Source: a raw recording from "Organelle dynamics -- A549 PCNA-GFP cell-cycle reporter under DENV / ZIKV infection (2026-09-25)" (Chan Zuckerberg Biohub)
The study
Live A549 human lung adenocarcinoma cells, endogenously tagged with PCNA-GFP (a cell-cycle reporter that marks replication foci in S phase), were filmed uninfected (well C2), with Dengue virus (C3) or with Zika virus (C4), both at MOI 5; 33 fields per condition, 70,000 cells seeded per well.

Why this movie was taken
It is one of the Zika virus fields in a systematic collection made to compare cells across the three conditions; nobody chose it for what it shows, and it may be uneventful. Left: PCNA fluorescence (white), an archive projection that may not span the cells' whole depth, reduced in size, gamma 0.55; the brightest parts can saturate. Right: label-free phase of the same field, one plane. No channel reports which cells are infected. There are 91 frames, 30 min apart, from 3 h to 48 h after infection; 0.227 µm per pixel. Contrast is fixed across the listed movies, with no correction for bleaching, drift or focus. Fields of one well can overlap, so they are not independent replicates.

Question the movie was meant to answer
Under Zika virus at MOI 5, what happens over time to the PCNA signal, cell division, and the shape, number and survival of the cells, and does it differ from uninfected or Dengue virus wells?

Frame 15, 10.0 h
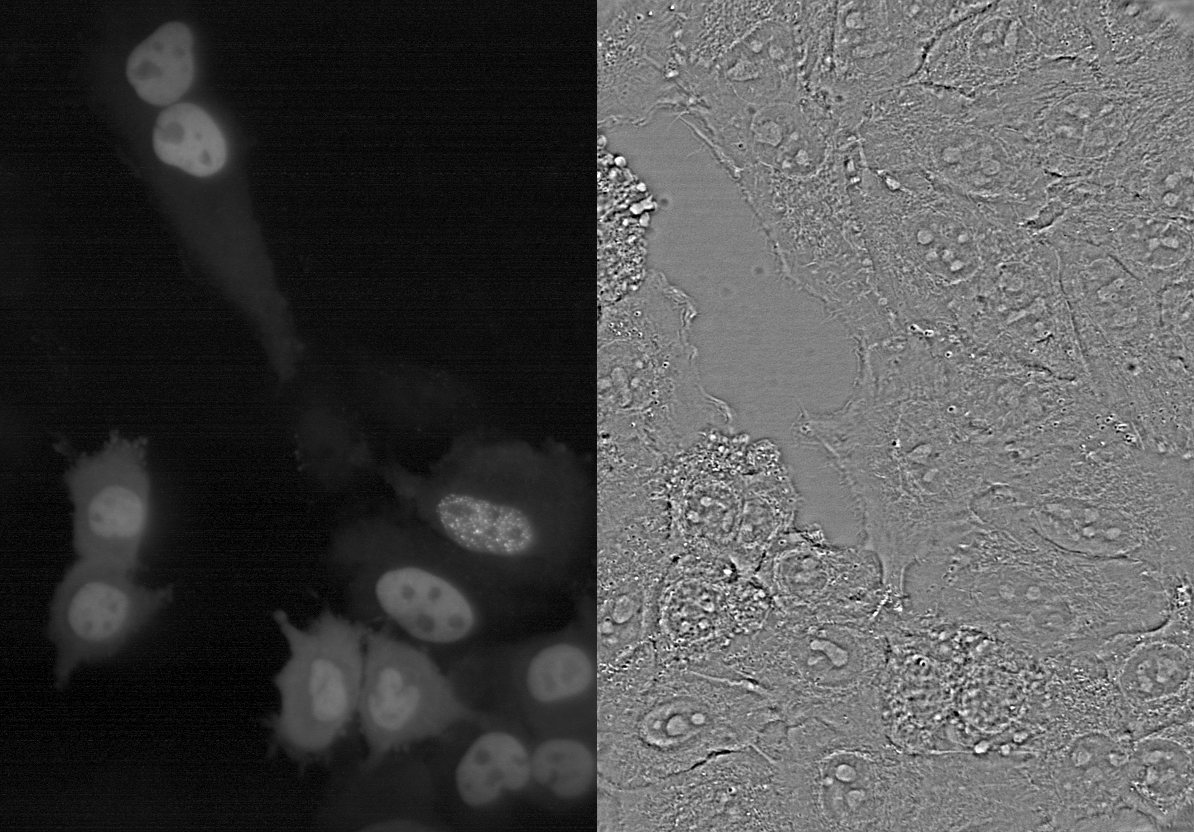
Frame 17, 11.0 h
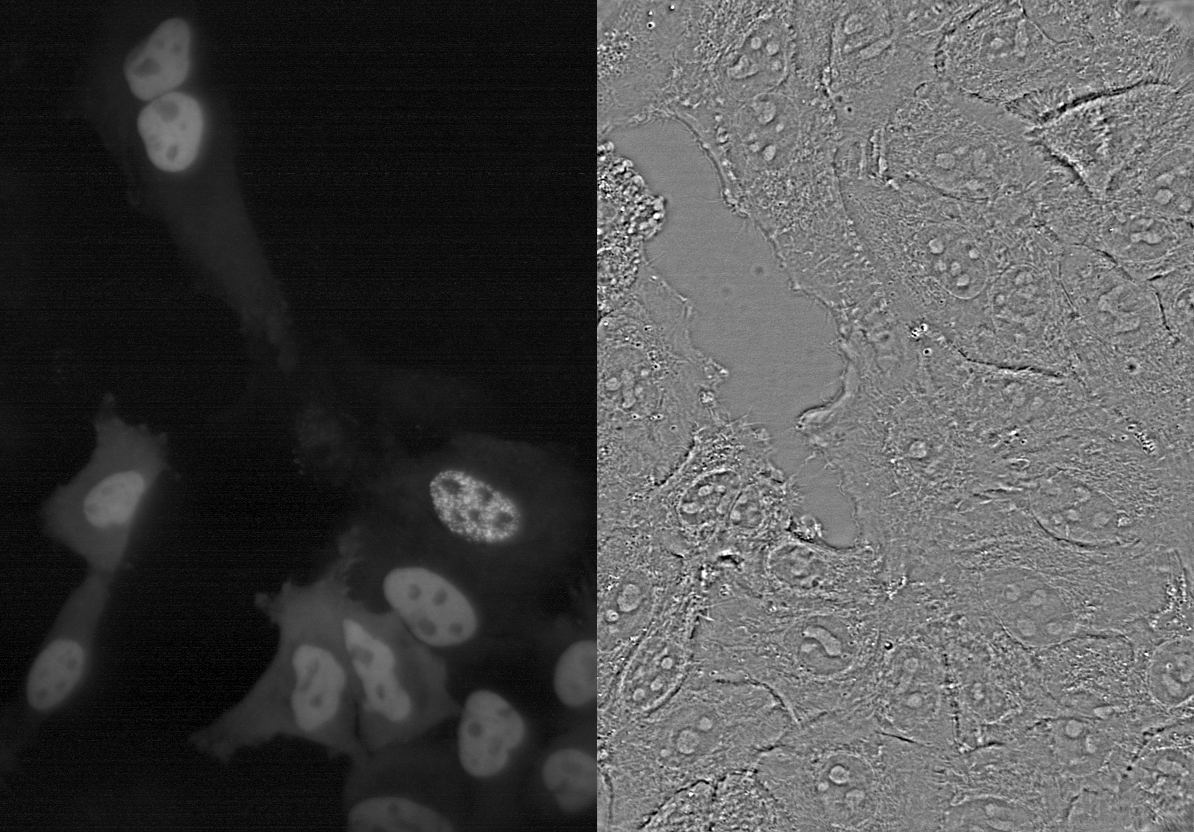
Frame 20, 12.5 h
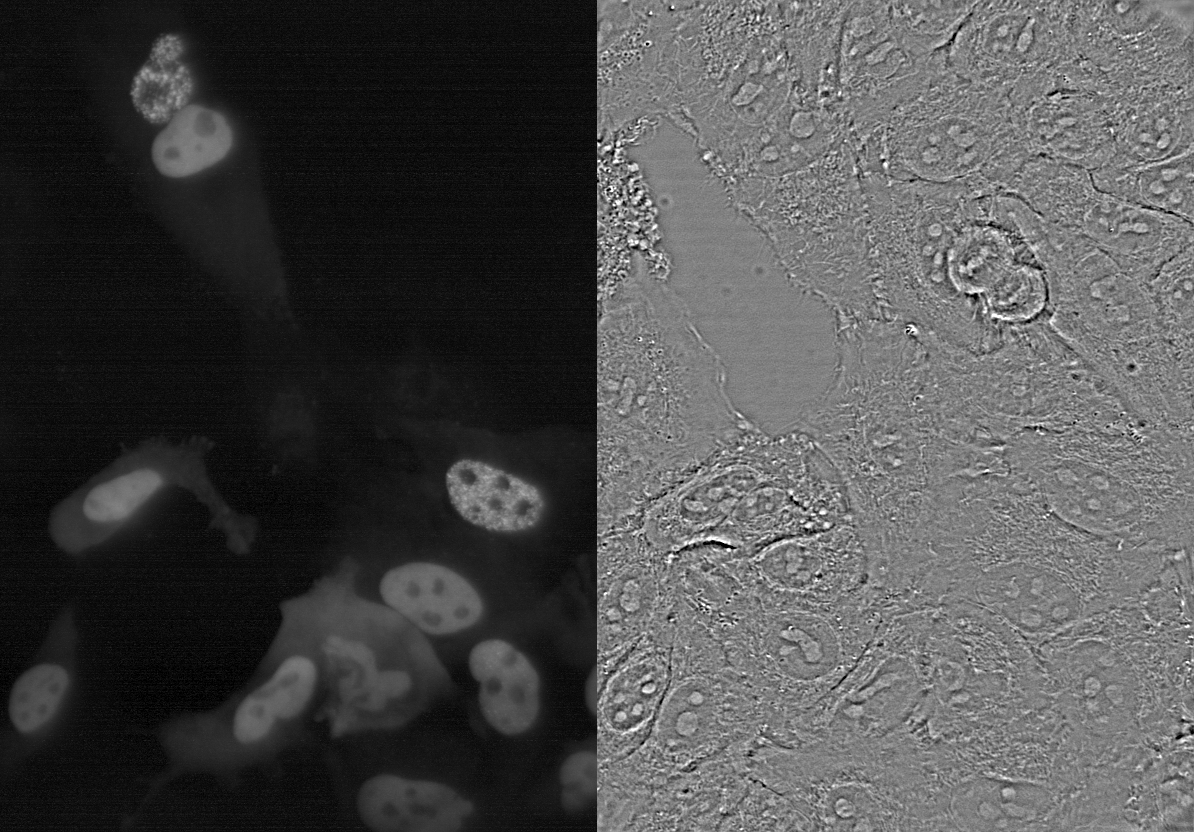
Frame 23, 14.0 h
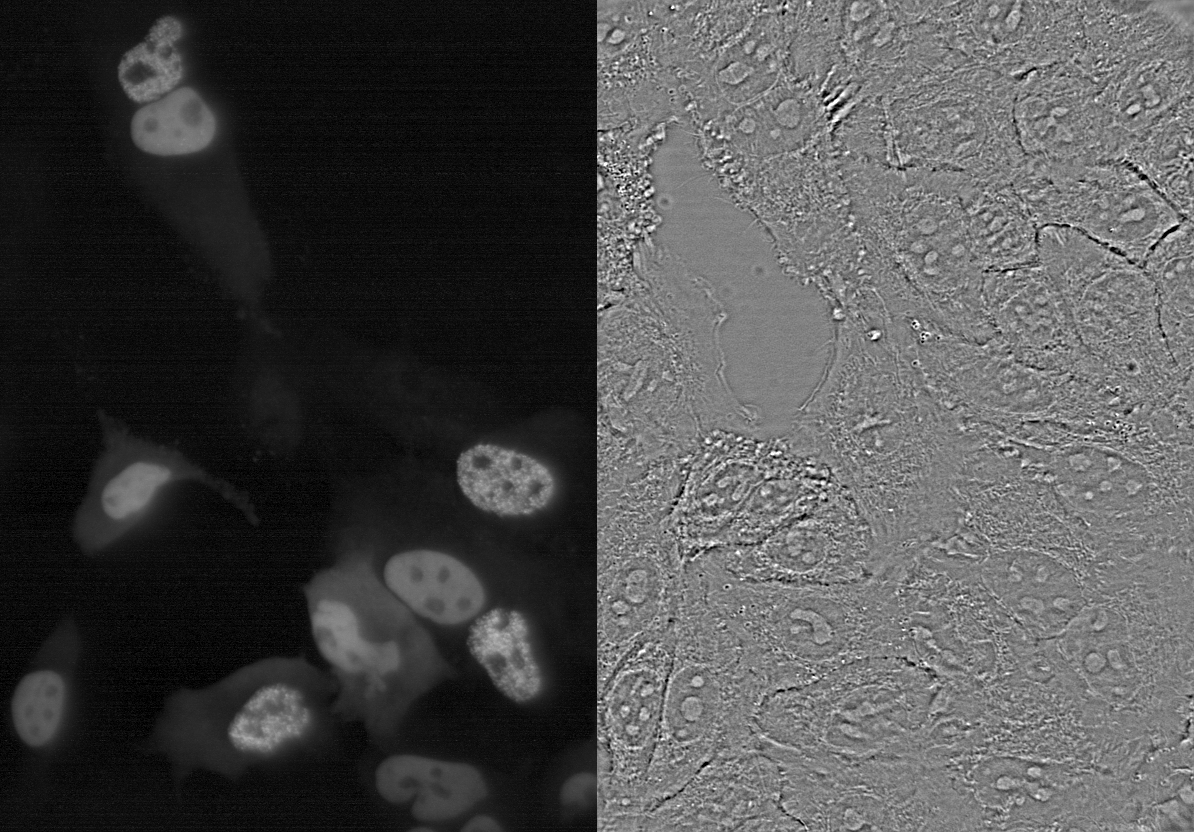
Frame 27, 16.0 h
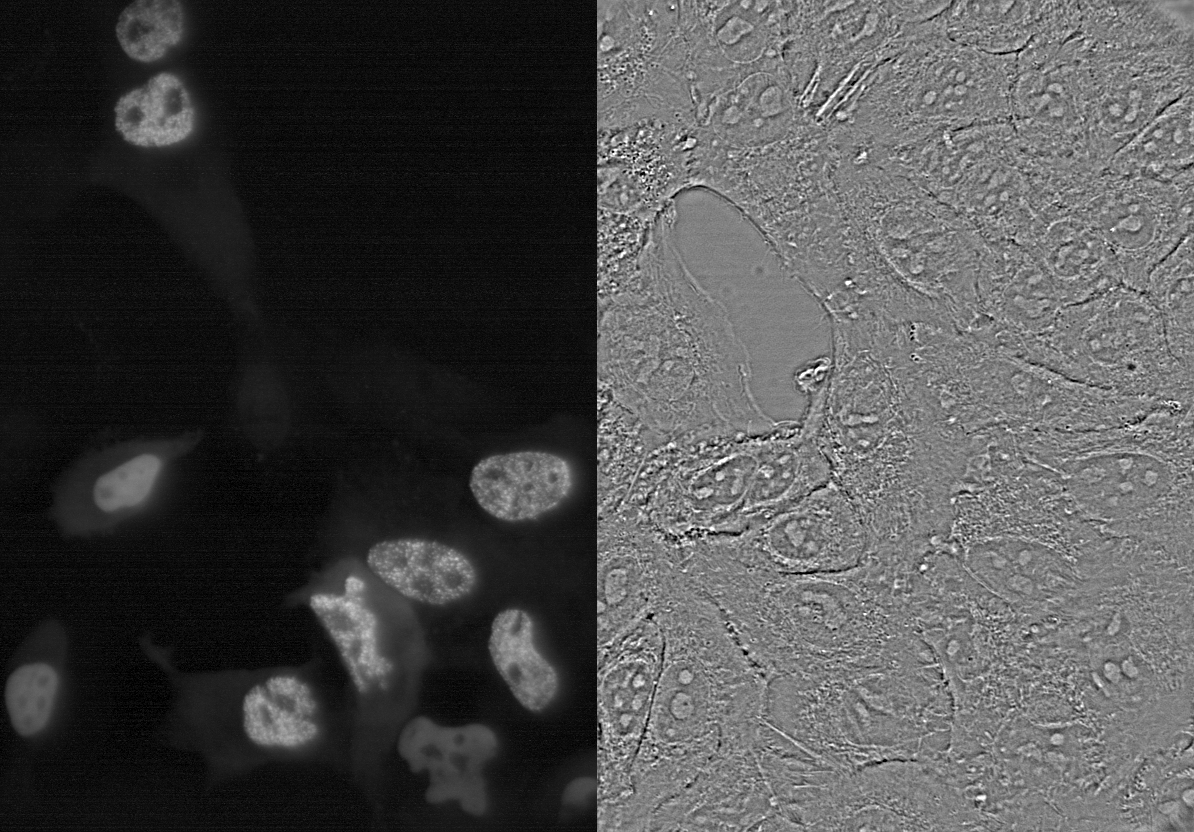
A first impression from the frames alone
Long S phase followed by at least 15 h without mitosis. Seen: this nucleus held PCNA foci from 10.0 to about 27.0 h, passed through few coarse foci at 26.0 to 26.5 h, became smooth, and when back in view from 32.5 h stayed undivided; the cell retracted at 36.5 h and respread. Known: clearing of coarse late-S foci marks the end of bulk replication. Two cells at the start of this movie rounded within 2 to 3 h of clearing, and uninfected cells held foci about 12 to 15 h (one at least 16 h). Inference: the cell replicated most of its DNA and then stopped in G2, or left the cycle with 4N DNA. The delay after S is more striking than the slightly long S. A viral cause is unproven because infection is unmarked and this is one cell.

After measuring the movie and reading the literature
Finished copying DNA, then did not divide
In a Zika virus well, a cell cut by the picture's edge stopped showing DNA-copying spots about 27 hours after infection and was not seen to divide; one fully visible cell in another Zika field did the same for 15 hours before apparently dying, while all 14 comparable uninfected cells that could be timed divided within 5 hours.

The limits come first. The cell is cut by the frame edge throughout its supposed arrest, no channel marks infection or DNA content, there is one well per condition, and Dengue was not examined.

A cell that has copied its DNA normally waits a few hours in G2 and divides. PCNA-GFP shows this: replication foci coarsen and vanish, then the nuclear envelope breaks down and PCNA floods the rounded cell. The first reader reported one Zika-well nucleus that finished S phase and did not divide for at least 15 h.

The S phase is real. Foci appear at 10.0 h, pass through the coarse late pattern and are gone by 27.5 h, about 17 h, against about 11.5-14.5 h for uninfected cells seen whole, though one uninfected nucleus held foci for at least 15 h. What follows is weaker than claimed. A single smooth edge is seen until 30.0 h; from 30.5 h the object has lobes and the nearby cytoplasm is twice as bright. Nuclear brightness is continuous, and visible mitoses take longer than one frame interval. So it is probably the same cell, misshapen, but another cell or an off-frame failed division remains possible. The retraction at 36.5 h belongs to an untagged neighbour.

The comparison supports the idea with small numbers. In two uninfected fields, 14 of 14 followed S exits led to mitosis in 1.5-4.5 h, six of them at 27.5 h or later. In Zika fields, 6 of 6 timed exits by 22 h divided in 1.5-3.0 h. After 27 h, 0 of 2 clear exits divided: this target, chosen for that reason, and a fully visible cell in field 0234 that cleared coarse foci at 28.5 h, lobed and dimmed for 15 h, and was followed by bright fragments at its position. A third cell lost its foci gradually and may never have finished S. Nothing was timed between 22 and 27 h. Other main-field nuclei kept foci for 16-29 h.

Seen: foci loss, no observed mitosis, lobed outlines in projection. Untested: G2 state, 4N DNA, viral cause, mechanism.

There is no source paper. The nearest paper opened, PMC9093132, reports the opposite, unscheduled mitotic entry, in neural progenitors; arrest under Zika is known there from an abstract. What is left as new is live S-to-mitosis timing in A549, from few cells: a modest new case of a known kind. Timing every S exit in all fields, with infection and DNA-content staining, would decide it.

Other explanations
1. Different cell at the border from f56 (about 20%). For: abrupt change to small lobes, cytoplasm doubling, and a tagged neighbour that had left by that border at about f20. Against: brightness 0.20 to 0.18 across the step; the fully seen repeat cell also lobes.

2. Mitosis or failed division mostly outside the frame, the lobes being new nuclei (about 10%). For: 3 h from f50 to f56 equals a normal G2 here, and brighter cytoplasm with several lobes looks post-mitotic. Against: the nucleus is still bright at f55, no rounding in phase, and visible mitoses need more than one 30-min interval.

3. S phase not truly finished (about 5% for the target). Against: full early-to-coarse-late sequence. It remains likely for 0234 track 1, and for main tracks 2 and 9, which keep fine foci for at least 16 h and about 29 h.

These three compete with the 65% above. On cause, a bystander response (interferon, dying neighbours) or a well effect cannot be separated from infection. Culture age alone is weakened, because 6 of 6 late uninfected exits divided, though in a different well.

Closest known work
Nearest opened: PMC9093132 (passages). Zika virus in human neural progenitors: DNA damage without Chk1/Chk2 activation, cytoplasmic cyclin A/CDK1, unscheduled mitotic entry, mitotic catastrophe. Same: Zika disturbs the approach to mitosis, abnormal nuclei. Differs: opposite direction, and it counts against a simple G2-checkpoint explanation here; other cell type, MOI 2, no live PCNA timing. What is left as new: live foci-loss-to-mitosis times in Zika-exposed A549 cells, from very few cells.
Not opened, abstracts only: PMC5133962, Zika-induced p53 activation, cell-cycle arrest and apoptosis in neural progenitors, the same general kind; PMC5180086, reduced proliferation, mitosis abnormalities and apoptosis; PMC10766649, flavivirus NS1 and SUN2 link the cytoskeleton to the nucleus, a lead for lobing; PMC13288479, Zika replication vesicles gather on one side of the nucleus in A549; PMC5354443, parvovirus B19 late-S and G2 arrest with 4N DNA, same phenotype class in another virus.

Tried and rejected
Field overlap to see beyond the border (main with 0264 only): correlation peaks weak (0.10-0.21) and inconsistent, none established. First tracker run gave no output, rewritten. Whole-object intensity at the border mixed nucleus and cytoplasm; border medians used instead, still contaminated by neighbours in some frames. The texture index is unreliable after lobing or death, so exits and mitoses were read by eye from strips, not blind to condition. Phase crops of 0234 track 5 came out blank, so its lack of rounding rests on PCNA images. Its link to the fragments at f85 is by position only; tracking was lost at f83. The reader's retraction was rejected.

Could the data form have produced it? The projection may miss depth, so lobes may be joined or overlap out of view and fading may partly be the nucleus changing height, bleaching or focus; lobing and dimming are therefore less secure than foci loss. Cropping at the frame edge could produce the target's apparent failure to divide. Neither projection nor 30-min sampling would easily hide a division of the fully visible 0234 cell for 15 h, since visible mitoses leave two daughters that persist.

